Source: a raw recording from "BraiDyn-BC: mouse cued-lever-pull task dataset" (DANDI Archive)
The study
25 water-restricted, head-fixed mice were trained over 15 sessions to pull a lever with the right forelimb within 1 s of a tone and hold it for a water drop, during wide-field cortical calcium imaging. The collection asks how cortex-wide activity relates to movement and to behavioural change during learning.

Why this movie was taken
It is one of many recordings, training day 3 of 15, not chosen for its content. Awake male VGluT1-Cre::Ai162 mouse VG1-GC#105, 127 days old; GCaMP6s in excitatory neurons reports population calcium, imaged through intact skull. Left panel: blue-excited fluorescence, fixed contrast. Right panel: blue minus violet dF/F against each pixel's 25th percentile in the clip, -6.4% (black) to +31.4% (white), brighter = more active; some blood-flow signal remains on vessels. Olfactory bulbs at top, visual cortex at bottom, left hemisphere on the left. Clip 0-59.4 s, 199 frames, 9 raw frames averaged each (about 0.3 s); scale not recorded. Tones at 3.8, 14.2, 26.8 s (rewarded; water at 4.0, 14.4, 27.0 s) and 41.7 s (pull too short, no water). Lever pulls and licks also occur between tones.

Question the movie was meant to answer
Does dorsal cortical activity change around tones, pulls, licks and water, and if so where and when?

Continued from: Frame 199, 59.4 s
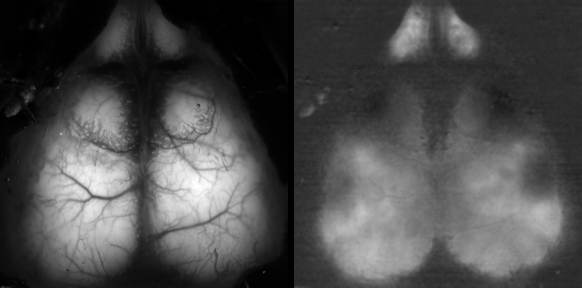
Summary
In this mouse's dorsal cortex, excitatory populations, linked by callosal, long-range and thalamic connections, repeatedly become active together, then fall quiet. GCaMP6s showed bilateral bursts about every 2-6 s, and after the first 2 s every burst accompanied a recorded lever pull with licking (15 in all, 11 without a tone). Most began in frontal and lateral cortex (25.8, 41.4-42.0, 57.6 s), spread across both hemispheres, then concentrated in central somatosensory cortex (6.3, 19.8, 42.9, 58.2 s). Averaged around pull onset, frontal cortex peaked at about 0.6 s, forelimb and central somatosensory cortex at 0.9-1.2 s and the olfactory bulbs at 1.5 s. Frontal areas usually shut down first; somatosensory or visual cortex lasted longest. Areas then often undershot their usual level, probably mainly from suppressed firing, since uncorrected frontal fluorescence fell too and blood inflow did not match the troughs.

Movement and arousal probably engage frontal and lateral areas, with mouth, whisker, limb and trunk feedback following. Forelimb somatosensory activity tracked body movement closely (r = 0.88 over 2 s bins), visual cortex less so (0.56). Bursts varied: somatosensory activity was prolonged after the third reward (28.2-30.3 s), brief at 36.0-36.9 s and left-biased at 38.1 and 42.9 s. Visual cortex outlasted the rest at 36.9, 51.0 and 56.4 s. The olfactory bulbs often trailed cortex and were strongly active at the end (59.4 s).

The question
Yes for pulls with licks; not separably for tone and water. Activity changes around all four tones: frontal and lateral areas first, then somatosensory cortex within roughly 1-2 s (5.1-6.3, 14.7-17.1, 27.0-29.4, 42.0-43.5 s). But similar bursts accompany uncued pulls and licks (10.2, 22.3, 37.4, 49.2, 57.0 s). Frontal cortex rose before the tones at 14.2, 26.8 and 41.7 s, with no pull or lick and little body movement, and before some uncued pulls (21.9, 48.6, 52.8 s), so preparation or arousal is likely. Other mice show cortical activity that predicts self-initiated lever pulls seconds ahead (PMC9671502). The tone neither started those rises nor is likely to suffice: in this mouse the next day, nine tones without pulls evoked no burst, while pulls did. Water is not needed (42.0 s). Central somatosensory cortex stayed raised longer after rewards (about 2.7-3.9 s, against 1.5 s on average for uncued bursts), but pulling and licking were usually longer too, so reward itself is unresolved. Brief lick-free pulls (29.5, 55.6 s) brought no new frontal burst, so licking or wider body movement may matter more than the lever. Left bias at 42.9 s fits a right-paw pull, but many other pulls were right-led.

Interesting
1. Late activity encircles quiet lateral ovals, which often lead at onset (26.7, 48.9 s), then dim relative to their surroundings. Whisker or mouth cortex may be engaged early, then suppressed. The sequence is fairly certain, the identity is not. Map whisker, lip and paw responses, film the face and record inhibitory neurons.

2. Anterolateral and medial frontal cortex shut down in different orders: medial first at 42.9 s, anterolateral first at 58.5-59.4 s. They may carry separate licking and limb or preparatory signals. Moderate confidence that they dissociate, low for function. Align each to pulls and licks over many trials, then silence each optogenetically.

3. Olfactory bulb activity often peaks as cortex falls (9.0, 36.3, 59.1 s), lagging frontal cortex by about 0.9 s over the clip. Sniffing may follow movement or arousal, or bulb calcium may be slower; blood is a minor contributor, since uncorrected bulb fluorescence shows nearly the same course. The lag is moderately certain; its cause is unknown. Record respiration and pupil alongside the bulbs.

